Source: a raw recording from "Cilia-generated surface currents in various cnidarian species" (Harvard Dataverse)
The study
Live cnidarians of many groups (corals, anemones, octocorals, hydrozoans, jellyfish and others) were filmed with fluorescent beads to trace any water movement along the body surface. Usually there are three specimens or colonies per species; no treatments or controls are recorded.

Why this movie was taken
It is one recording of that survey: live Menella sp., colony #2, a gorgonian octocoral (branches bearing retractile eight-tentacled polyps). A concentrated suspension of 63-75 µm beads was applied at an unrecorded time. Single view, magnified colour camera, red fluorescence lighting. Beads are bright dots or clumps, discs when out of focus; glow enlarges them. Tissue tint depends on lighting; no tissue stain is recorded and cilia are not labelled. Orientation and µm/pixel are unknown. 300 frames, 0.1668 s apart, cover 43.0 to 92.9 s of a 164 s video (taking 29.97 frames/s as real time), an excerpt chosen for a steady view; one frame in 5 kept, dark margins cropped. Whole-view shifts and focus or brightness changes can come from camera or operator. Beads can also move by sinking, leftover flow or the animal's own movements, and can stick in mucus.

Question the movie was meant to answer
Do beads move along the surface of this colony, and if so, where, in which direction and how fast?

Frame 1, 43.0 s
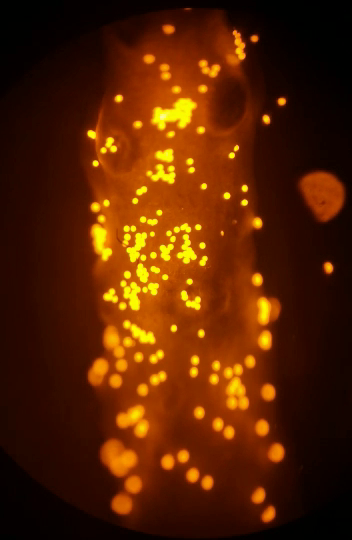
This is a branch of a *Menella* colony. In gorgonians, a thin living rind, the coenenchyme, covers a horny axis. It is stiffened by calcareous sclerites and threaded by gastrodermal canals that link the polyps. Each polyp can fold its eight tentacles inward and withdraw into a mound, the calyx. Extended polyps catch suspended food, while the rind between them must stay clear of settling particles. In many reef corals, epidermal cilia drive water and mucus over the surface. Whether the epidermis of this octocoral does so is what the beads test: ciliary transport should carry neighbouring beads along consistent paths, whereas a passive or mucus-bound surface should leave them in place.

The polyps appear withdrawn, since no tentacle crown is visible. A rimmed mound near one edge, with a few beads on it, and a dark oval recess on the opposite side are probably calyces. The coenenchyme already carries many beads, some single and many in clumps, which suggests settling and perhaps mucus adhesion, though beads can also clump before landing. Beads toward one end of the branch look larger because that part lies out of focus. A few beads lie beyond the tissue edge. One frame cannot show whether any bead is being transported.

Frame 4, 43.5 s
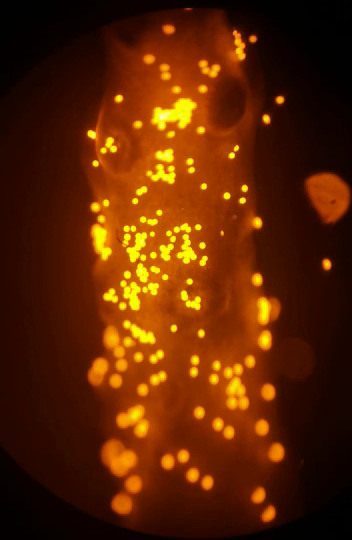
Most of the rind is not carrying its beads: singles and clumps across the coenenchyme, including those on the rimmed mound, keep their places for half a second while the branch itself stays still. The surface is not wholly idle, though. Near the edge below the dark recess, one bead of a pair creeps about half its own diameter inward and toward the recess, while its partner stays put. Beating epidermal cilia could be pushing it, with mucus or firmer contact holding the neighbour, but so could water drifting past a loosely held or still unsettled bead.

The surrounding water is moving. Two beads beside the branch shift toward the recess end and closer to the tissue, yet a large, clipped disc, probably a bead far out of focus and partly cut off by the optics, drifts away from the branch. These opposed paths rule out a simple camera shift and suggest depth-varying or circulating flow, either leftover or generated by the colony. One creeping bead does not yet establish ciliary transport.

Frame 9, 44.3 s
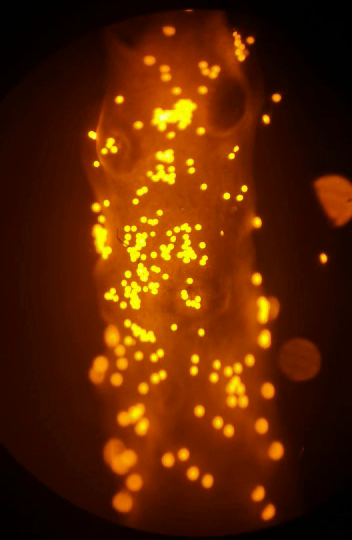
The creeping bead is now being carried steadily along the rind. It advances in small, nearly even steps, inward and toward the recess, covering roughly two-thirds of its apparent diameter in 0.83 s, while its partner and the clumps nearby hold their places. Its smooth pace and unchanged course favour sustained transport over a brief jostle. Epidermal cilia beating beneath a bead not fixed in mucus could do this, but near-surface drift would look similar.

Water beside the branch keeps layered motion. The free bead farther out moves in nearly the same direction, toward the recess end and closer to the tissue, and another beside the recess also closes in. Two strongly defocused discs, one of them clipped and both probably out-of-focus beads, drift outward. Such inflow and outflow at different depths could be a colony-driven circulation or residual flow. The slight convergence of settled beads toward mid-branch looks like a focus or magnification change, not tissue contraction. No polyp visibly emerges.

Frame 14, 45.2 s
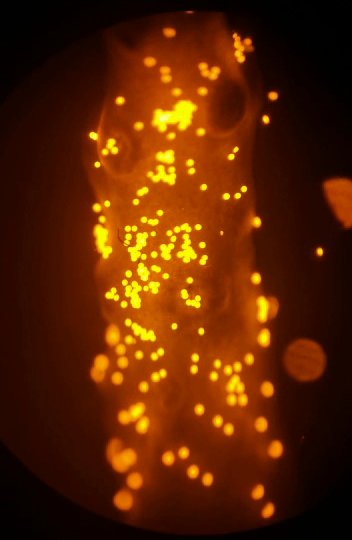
The rind keeps moving one bead while holding its neighbours. The creeping bead below the recess advances by nearly half of its apparent diameter in 0.83 s, again inward and toward the recess, closing on a partner that stays put. Scaled by bead size, that is very roughly 40 µm/s, slower than over the preceding interval; the estimate is rough because glow enlarges the bead. The motion remains smooth, so the bead is probably rolling or gliding rather than firmly anchored, though a slack mucus thread to its partner could also draw it in.

The free bead beside the branch covers roughly two to three times that distance on a similar heading. Slower travel at the surface could reflect contact drag on a cilia-driven bead, but also outside water slowed by friction against a passive wall, so the difference does not identify the motor.

Near the recess, the outer free bead moves closer to the tissue while its neighbour barely moves. Above the recess, a loose bead nears an edge clump. The two defocused discs continue outward, so opposed flow persists. The polyps remain withdrawn.

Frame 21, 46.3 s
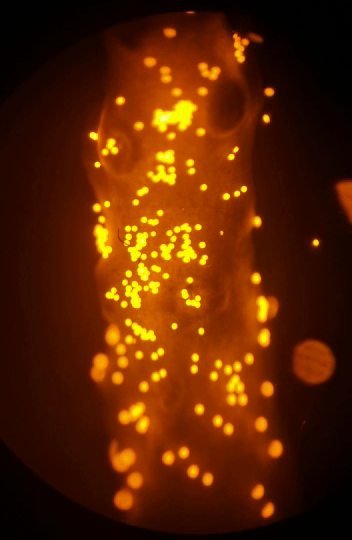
The rind still transports its single creeping bead, but now steers and slows it. Below the recess, the bead gains about two-fifths of its apparent diameter in 1.17 s, very roughly 25 µm/s and well below its pace in the preceding interval. It heads almost straight toward the recess end, with little further inward movement, while the beads on either side stay fixed. A turn this close to a stationary neighbour could mean that the bead is rolling around an obstacle or a mucus patch, being drawn in by a mucus thread, or following flow that bends there. Either cilia or passing water could still drive it.

Water beside the branch carries its free bead about four times as far on a similar but more inward course. The outer bead near the recess closes on the tissue while its neighbour barely moves. A loose bead above tucks into the edge clump as an elongated image, probably a defocused bead clipped by the optics, swings away behind or in front of it. The two defocused discs keep drifting outward. On the opposite flank, far from the recess, an out-of-focus bead narrows to a crescent as the branch hides it. The other settled beads hold and the polyps stay withdrawn, so any ciliary drive fails to shift most of the load.

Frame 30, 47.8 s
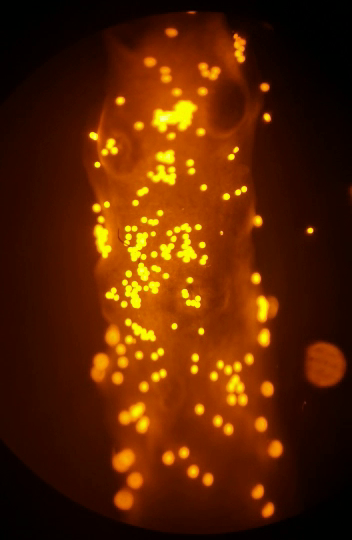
The rind is now slowing its one mobile bead and turning it back toward its partner. Below the recess, the creeping bead advances about a third of its apparent diameter in 1.5 s, very roughly 15 µm/s. It still moves toward the recess end but now slightly outward, so its inward travel has reversed as it curls around the stationary partner, which it almost touches. The water has not stopped: the free bead beside the branch covers nearly two diameters over the same time, heading toward the recess end and inward, very roughly 100 µm/s. The slowdown is therefore probably local, through mucus, contact or boundary-layer drag. A bead pushed by cilia or by flow could be caught this way, and a shortening mucus link would also fit the curling approach, so the motor remains unidentified. Such captures might help build the clumps on the coenenchyme.

By the recess, the outer bead keeps closing on the tissue while its neighbour shifts slightly the other way. The loose bead above has joined the edge clump, and the elongated image fades from view. With the two discs still moving outward, opposed flow persists. On the opposite flank, the bead that had narrowed to a crescent is now hidden behind the branch. Most other settled beads hold their places, and no polyp emerges.

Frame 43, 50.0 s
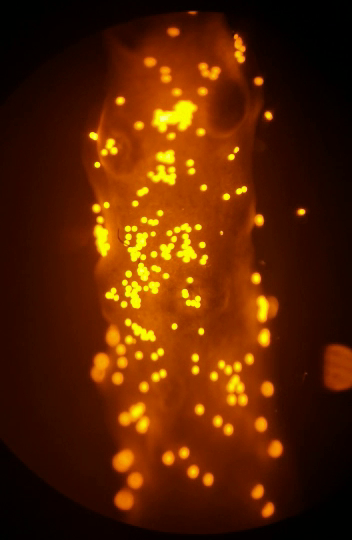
The coenenchyme has nearly stopped its one mobile bead. It gains only about a third of its diameter in 2.2 s, very roughly 10 µm/s, still curling outward, and now rests against its partner, which hasn't been pushed along. Contact or mucus probably holds the pair against whatever force moved the bead, so this looks like capture rather than onward clearance. Slight shifts in a bead at the branch end and in one on the margin below the recess are too small to establish a shared ciliary path.

Water still delivers particles to the tissue. The free bead covers nearly three diameters toward the recess end and inward, roughly 110 µm/s, with no slowing, while the outer bead beside the recess reaches or overlaps the margin. Its neighbour edges slightly outward, and the large defocused disc is leaving the field. Such split paths fit circulating flow at different depths, whether cilia-driven or residual. The polyps stay withdrawn, with no tentacles taking up the arriving beads.

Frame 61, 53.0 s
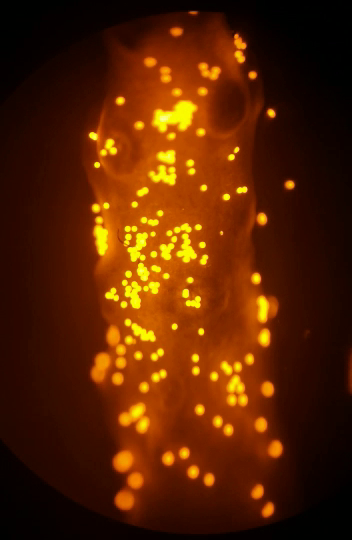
The coenenchyme still holds nearly its whole load, but a few beads now creep slowly. The captured pair below the recess barely changes, so the capture persists. The margin bead below the recess and the one at the branch end, whose shifts were previously too small to interpret, keep drifting toward the recess-side margin, each by roughly a third of its apparent diameter. Farther down the branch, a bead closes on its neighbour by a similar amount in nearly the same direction. That is outward, whereas the captured bead had first crept inward, so the rind shows no uniform direction of travel. Weak local ciliary pushing, rolling down the curved flank or water drag could each explain this.

The water beside the branch stays faster: its free bead covers about three and a half diameters toward the recess end and inward, very roughly 115 µm/s and no slower than before, and a faint particle runs the same way even faster. The outer bead beside the recess now overlaps the tissue, though contact is unproven, while its neighbour drifts outward. No polyp emerges.

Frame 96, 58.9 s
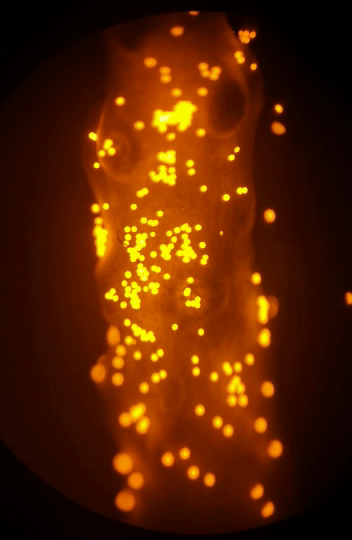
The water flanking the branch now shows a curved path: particles run in toward the tissue, along it, then away near the recess end. The free bead keeps its earlier pace, but its inward drift fades until it travels almost parallel to the branch, while its slower neighbour by the recess still edges outward. Farther along, the bead that had reached the margin slides toward the branch end and finally veers slightly outward, and the edge clump's outer beads swing away from the rind while its base stays put, probably held by mucus. Another bead enters along an inward course, so the supply continues. Cilia or leftover circulation could drive this.

The margin bead below the recess has moved about a diameter outward into clear water. It was therefore probably suspended or barely attached, which weakens my earlier reading of it as creeping on the rind. On the opposite flank, far from the recess, one of two overlapping out-of-focus beads shrinks to a faint crescent behind the tissue edge, perhaps slipping around the branch. The captured pair and nearly all the settled load stay put, so organized surface clearance is still not evident. The polyps remain withdrawn.

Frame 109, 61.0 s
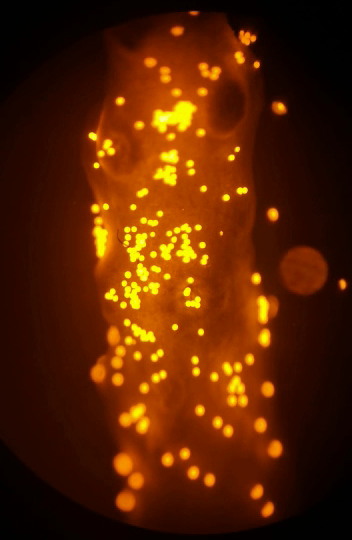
The coenenchyme shifts clumped beads in a short lurch while leaving single ones in place. Two neighbouring clumps between the rimmed mound and the recess slip together toward the recess side by about half a bead diameter, most of it in about 1.5 s, very roughly 25 µm/s, and have nearly stopped by 61.0 s. Beads right beside them stay put, so this is not a camera shift. The upper clump moves as one piece, but the lower one folds, its outer arm swinging in and closing on a bead that had sat just apart. Mucus may link the two clumps, since they start together. A sliding mucus sheet, a brief ciliary push or extra water drag on a taller clump could each give such a slip. This weakens my view that settled clumps are simply anchored.

Beside the branch, the free bead travels almost straight toward the recess end at about its earlier pace and now overlaps its nearly still neighbour, which may lie at another depth. The newcomer approaches at a similar speed, while the margin beads drift outward. A large, sharply rimmed disc, probably a far-out-of-focus bead, brightens as it moves outward, so opposed flow persists. No tentacles emerge to feed.

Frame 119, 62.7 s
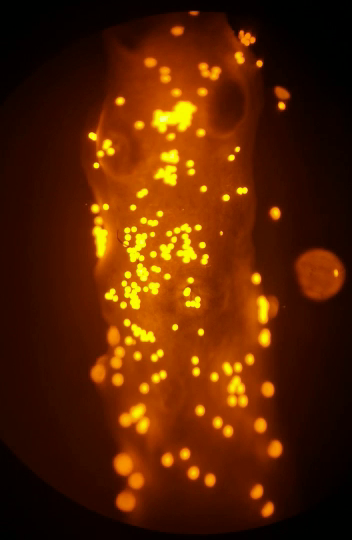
The coenenchyme is again holding its load. The two clumps between the rimmed mound and the recess, which had lurched, show no clear further movement in 1.7 s, so their slip was a short bout, not lasting carriage. A mucus raft that slips and re-anchors would behave this way, as would a brief pulse of drag; continuous ciliary transport fits less well.

The water beside the branch keeps moving in layers. The free bead passes its nearly still neighbour beside the recess and continues toward the recess end at about its earlier pace, neither stopped nor visibly deflected, which supports their lying at different depths. Farther out, the newcomer heads inward at very roughly 80-100 µm/s and crosses the large defocused disc, which is moving outward. The two margin beads drift slowly away from the tissue. Because this flow continues while the clumps rest, it does not by itself show that cilia are driving the surface. The polyps remain withdrawn.

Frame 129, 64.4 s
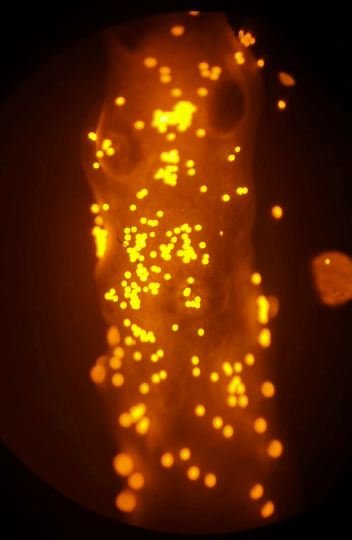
The water is turning away from the branch beside the recess, while the coenenchyme holds its load. The free bead that passed its slow neighbour keeps its pace, very roughly 80-100 µm/s, but now bends outward as it leaves. This extends the earlier curved path of inflow, travel along the branch, then departure. The newcomer still heads inward and toward the recess end at a similar speed, while the large defocused disc moves outward past it, so opposed layers persist.

Nearer the rind, the margin bead below the recess drifts outward several times more slowly. Cilia pumping strongly here should make water fastest just above the epidermis; slow water there would instead suggest drag at a passive wall. That leans toward leftover circulation, but only weakly, since the beads' depths are unknown. The two clumps that slipped earlier stay put, as do the captured pair and nearly all singles, and the polyps remain withdrawn.

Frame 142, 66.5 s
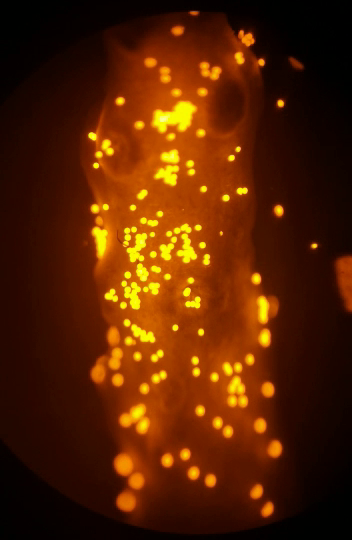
The water beside the branch keeps converging and parting in layers while the coenenchyme still holds its load. The newcomer bead drifts in steady steps, about as much inward as toward the recess end, covering close to three apparent diameters in 2.1 s, very roughly 100 µm/s. The bead that passed the recess continues outward at a similar pace and dims as it nears the edge of the lit field. The large defocused disc also moves away, but leans slightly away from the recess end, so it probably rides a separate layer.

Closer to the rind, the margin bead below the recess creeps outward about ten times more slowly than the newcomer, and the near-still bead beside the recess has stopped edging outward. This again suggests slow water near the tissue, unlike strong pumping by epidermal cilia there, though unknown bead depths keep that tentative. The previously slipping clumps and the captured pair stay put. A few edge and mid-branch beads shift too little to reveal a common path, and no polyp emerges.

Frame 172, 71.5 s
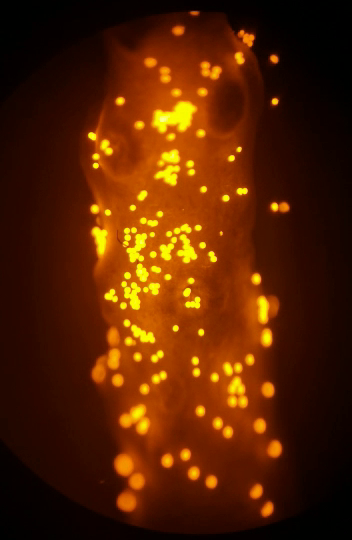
The coenenchyme lets a few more beads slip while holding nearly all the rest. At the recess-side edge of the mid-branch clusters, a touching pair glides about one bead diameter toward the recess side, roughly 15 µm/s, while the bead just beside it stays put. The two stay joined but swing about 30° around each other, so they are bound, perhaps by shared mucus, yet free to turn. Their heading is like that of the earlier sliding clumps. On the opposite flank, one bead creeps inward and away from the recess end, and a bead that had sat in the group on the rimmed mound, probably a calyx, slides outward to the mound's margin at under 10 µm/s. No single surface direction emerges.

The slow water near the branch has changed course. The margin bead below the recess, which had drifted outward, now moves inward and speeds up, as does the near-still bead beside the recess, while one at the upper margin breaks away and accelerates outward. The newcomer keeps about 100 µm/s, turning more parallel to the branch and blurring as it changes depth. Such reversals suit unsteady residual flow better than constant ciliary pumping, though changes in depth could contribute. The polyps remain withdrawn.

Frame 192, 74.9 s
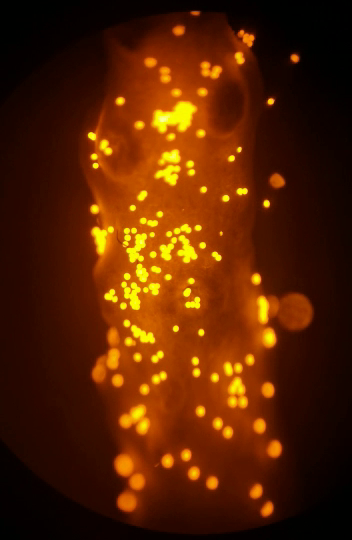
The coenenchyme keeps carrying a few beads while holding the rest. The touching pair at the edge of the mid-branch clusters gains about another three-quarters of a bead diameter toward the recess side, still roughly 15 µm/s, leaving its neighbour behind, and swings a further 20° or so as it goes. This drift is more sustained than the earlier clump bouts, so slow ciliary carriage of a small mucus raft becomes more plausible. The turning also allows a pair rolling down the flank or pivoting in passing water.

On the opposite flank, the previously creeping bead runs away from the recess end and speeds up, roughly from 40 to 90 µm/s, nearing the edge clump. It may have loosened from mucus, rolled downslope or entered faster water.

Beside the recess-side flank, the newcomer keeps about 90 µm/s toward the recess end, overtaking the slower margin bead, which continues inward. The upper bead moves outward at perhaps 70 µm/s. A strongly defocused disc appears at the lower margin and shifts slightly outward, consistent with layered flow. The polyps remain withdrawn.

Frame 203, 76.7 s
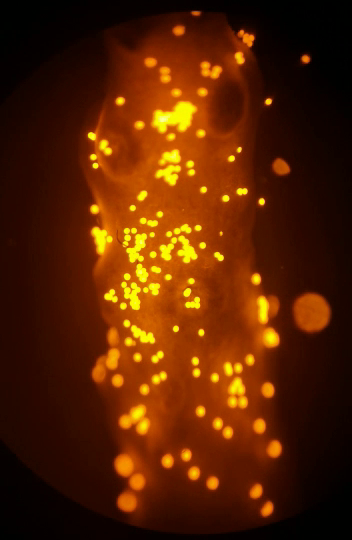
The coenenchyme keeps moving one small raft while briefly checking another bead. The touching pair beside the mid-branch clusters gains nearly half a bead diameter toward the recess side, still very roughly 15 µm/s, while the neighbouring clump holds its place. This even pace, kept up as nearby water changes course, modestly strengthens slow ciliary carriage of shared mucus, though rolling or drag could do the same. On the opposite flank, the fast bead runs another one and a half diameters or so away from the recess end, meets the edge clump, slides along its inner side and stalls there by 76.7 s, probably through contact or mucus.

The water still splits by depth. The newcomer, now strongly blurred, keeps about 90 µm/s toward the recess end but has bent outward, repeating the arc of the earlier free bead. Nearer the tissue, the margin bead continues inward at under half that speed, and the bead beside the recess also edges inward. The defocused disc moves steadily outward, as does the upper bead. A lasting circulation fits, but its driver remains unknown. The polyps stay withdrawn.

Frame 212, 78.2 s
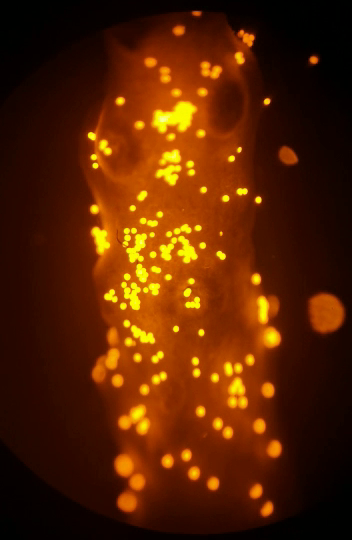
The coenenchyme keeps carrying its small raft. The touching pair beside the mid-branch clusters gains more than a third of a bead diameter toward the recess side, very roughly 15-20 µm/s, while its neighbours stay put. The pair holds its orientation over this stretch after turning over the preceding seconds, so it is sliding as a bound unit now but is not fixed in one heading. That suits slow carriage of shared mucus, although sliding down the flank or steady drag could look the same.

On the opposite flank, the bead that had stalled beside the edge clump frees itself and slides about another diameter along the clump, away from the recess end, so contact with the clump delayed it without capturing it.

The surrounding water keeps its split pattern. The blurred newcomer continues outward and toward the recess end at about 90-100 µm/s, and the defocused disc and upper bead also leave. The margin bead still moves inward, but at only about a quarter of the newcomer's speed as it nears the tissue edge, consistent with wall drag. A faint fleck drifts across the lower branch toward the recess end, probably in overlying water, passing beads that do not move. Flow alone therefore does not clear the settled load. The polyps remain withdrawn.

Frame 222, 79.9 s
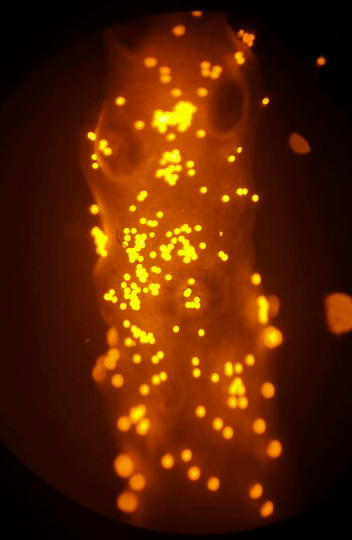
The coenenchyme is still carrying its small raft. The touching pair beside the mid-branch clusters gains about another third of a bead diameter in 1.7 s toward the recess side, again roughly 15 µm/s, while the clusters behind it stay put. Its nearly constant pace over many seconds keeps slow ciliary carriage of bound mucus plausible, but a slide down the flank could be just as steady. On the opposite flank, the freed bead slides more than a diameter farther along the edge clump to its lower end, away from the recess end, at very roughly 60 µm/s. The two movers differ in direction and speed, so this remains local transport, not sweeping of the whole surface.

The water delivers another bead to the rind: the margin bead moves inward by about half its diameter, roughly 20 µm/s, and now overlaps the tissue edge, though contact is unproven. The bead beside the recess also edges inward. Farther out, the blurred newcomer keeps leaving at about 100 µm/s toward the recess end, and the defocused disc, now clipped, is leaving the field. Fast outer water beside slow inflow near the tissue still fits wall drag. The polyps remain withdrawn.

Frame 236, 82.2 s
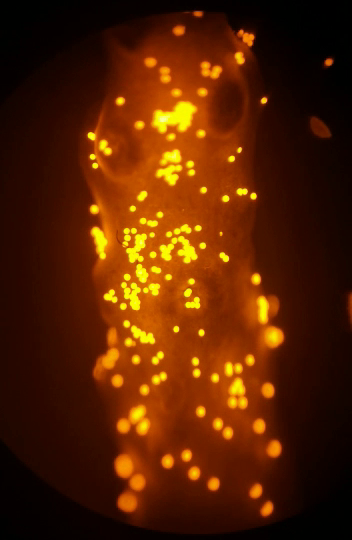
The coenenchyme is carrying its small raft more slowly. The touching pair beside the mid-branch clusters gains only about a quarter of a bead diameter toward the recess side in 2.3 s, roughly half its earlier pace, without separating or turning over this stretch. A mucus raft meeting more drag, patchy ciliary beating or a gentler slope could each explain the slowing, which weakens the case for steady carriage. On the opposite flank, the bead that slid along the edge clump slows at its lower end. The bead that came off the rimmed mound shifts outward by about a third of its diameter while the one below it stays, so surface motion remains local and mixed in direction.

The margin bead below the recess moves farther over the tissue edge, obliquely inward and toward the recess end, at roughly 15 µm/s. The blurred newcomer leaves at about 120 µm/s, still consistent with slow near-wall water. A large defocused disc is nearly gone from the field. The polyps remain withdrawn.

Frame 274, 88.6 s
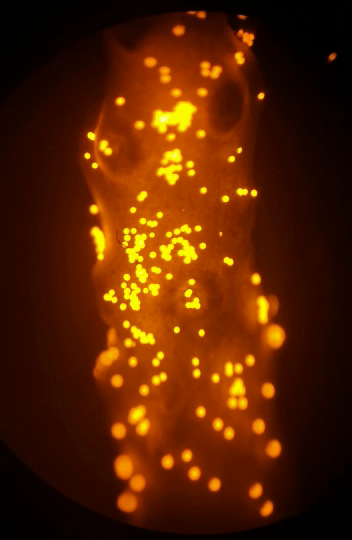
The coenenchyme lets a few beads slide outward on both flanks while still holding nearly all its load. The touching pair beside the mid-branch clusters stays joined, swings about another 15° and gains about one bead diameter toward the recess side and away from the recess end, roughly 10 µm/s. On the opposite flank, the bead that came off the rimmed mound moves outward by most of a diameter, and farther down a defocused bead, already edging from its clump, separates and slips outward by about half its apparent width. Movement away from the midline on both sides, bead by bead rather than in a sheet, suits beads or mucus rafts slipping down a rounded branch. Patchy cilia could also push outward, but this weakens my ciliary-carriage reading of the pair.

Near-surface water remains slow: the bead beside the recess edges inward at about 10 µm/s, and the margin bead below it nearly stalls at the tissue edge. The blurred newcomer leaves outward much faster before disappearing, consistent with drag near the rind. The polyps remain withdrawn.

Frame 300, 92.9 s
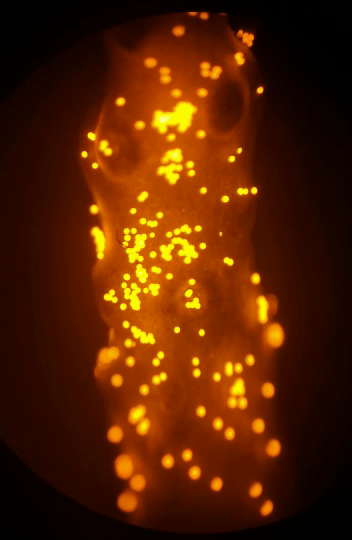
The coenenchyme lets several more beads creep away from the midline while its small raft comes to rest. The touching pair beside the mid-branch clusters barely moves in 4.3 s, so its transport was temporary, like that of the earlier clumps. On the opposite flank, the defocused bead that left its clump keeps slipping outward and away from the recess end by about a third of its apparent width, while one nearer mid-branch and the bead that came off the rimmed mound also creep outward. Two beads on the recess-side half shift slightly the other way, with stationary neighbours ruling out a zoom change. Diverging, stop-start motion of roughly 5-15 µm/s fits beads slipping down a rounded branch better than coordinated ciliary sweeping, though patchy cilia remain possible.

The bead beside the recess now travels along the tissue edge toward the recess end, about one diameter, roughly 15 µm/s. The margin bead below it creeps the same way more slowly, by about two-fifths of a diameter, and ends level with the captured pair. Both could be following slow water along the edge. Most of the load barely moved, so this stretch shows no organized surface current. The polyps remain withdrawn.

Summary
A gorgonian's coenenchyme must shed or tolerate particles landing between its polyps. Here the rind mostly held its load: from 43.0 to 92.9 s most beads and clumps kept their places, probably through mucus, contact or weight, and no polyp visibly opened. A few beads slipped locally. One crept inward below the recess from 43.5 s, slowed steadily, curled back outward after about 46 s and was arrested against a stationary partner by about 50 s. Two clumps lurched toward the recess side between 59 and 61 s, one of them folding, then crept only slightly. A touching bead pair left the mid-branch clusters between 66.5 and 71.5 s, travelled at roughly 15 µm/s while turning, slowed from about 80 s and had stopped by 92.9 s. On the opposite flank, beads slipped outward or out of sight at several times: one left the rimmed mound gradually and reached its margin by 71.5 s, another ran away from the recess end from about 70 s and slid past an edge clump, and a third separated from its clump late in the movie.

Water beside the branch moved faster, about 80-120 µm/s, with opposed layers and curved paths. Slow beads near the tissue drifted outward, then turned back by 71.5 s.

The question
The movie answers this partly. Some beads do move along the surface, on both flanks and around mid-branch, mostly at about 5-20 µm/s. Two went faster: the first creeper began near 50 µm/s, and the running bead on the opposite flank reached roughly 60-90 µm/s. These speeds are scaled from bead size and are rough. Directions differ: inward, then back outward, for the first creeper (43.5-50.0 s), toward the recess side for the clumps and pair (59-61 s and 66.5-88.6 s), away from the recess end for the running bead (about 70-82 s), and outward for others on the opposite flank. Stationary neighbours exclude camera motion. I saw no organized current across the rind. In two black corals, small tracers near ciliated tissue average about 270-340 µm/s [PMC13319206]; nothing like that shared, fast motion appears here, though these much larger beads may sit too heavily to report weak cilia. The movie cannot identify the motor: patchy cilia, slipping mucus, gravity and water drag all remain possible. Faster beads beside the branch, clearest at 62.7-76.7 s, show water movement, not proven surface transport.

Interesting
1. The touching pair stayed joined while crossing about five bead diameters of rind, yet turned through roughly 90°. Mucus may bind beads into small rafts that slip, pivot or are carried by cilia. The joint travel and turning are clear; mucus is a guess. Labelling mucus and tilting or inverting the branch would separate slope from cilia, and high-speed imaging could show beating.

2. Two slow beads near the recess-side margin drifted out, then back in, and the lower one ended in line with the captured pair at 92.9 s. This suggests unsteady flow that may repeatedly deliver particles there. The reversal is clear, but capture is unproven. Side-view tracking, repeated over a dead branch or inert cylinder, would test it.

3. One of four beads on the rimmed mound left its group and moved outward past the mound's margin, about 18 pixels' worth of bead creep, or some three diameters, in 50 s. Calyces may shed particles even with polyps withdrawn. The departure is clear, but my confidence in an active cause is low, because slope explains it equally well. Comparing bead retention on calyces and on rind of matched slope, with live and killed tissue, would test this.

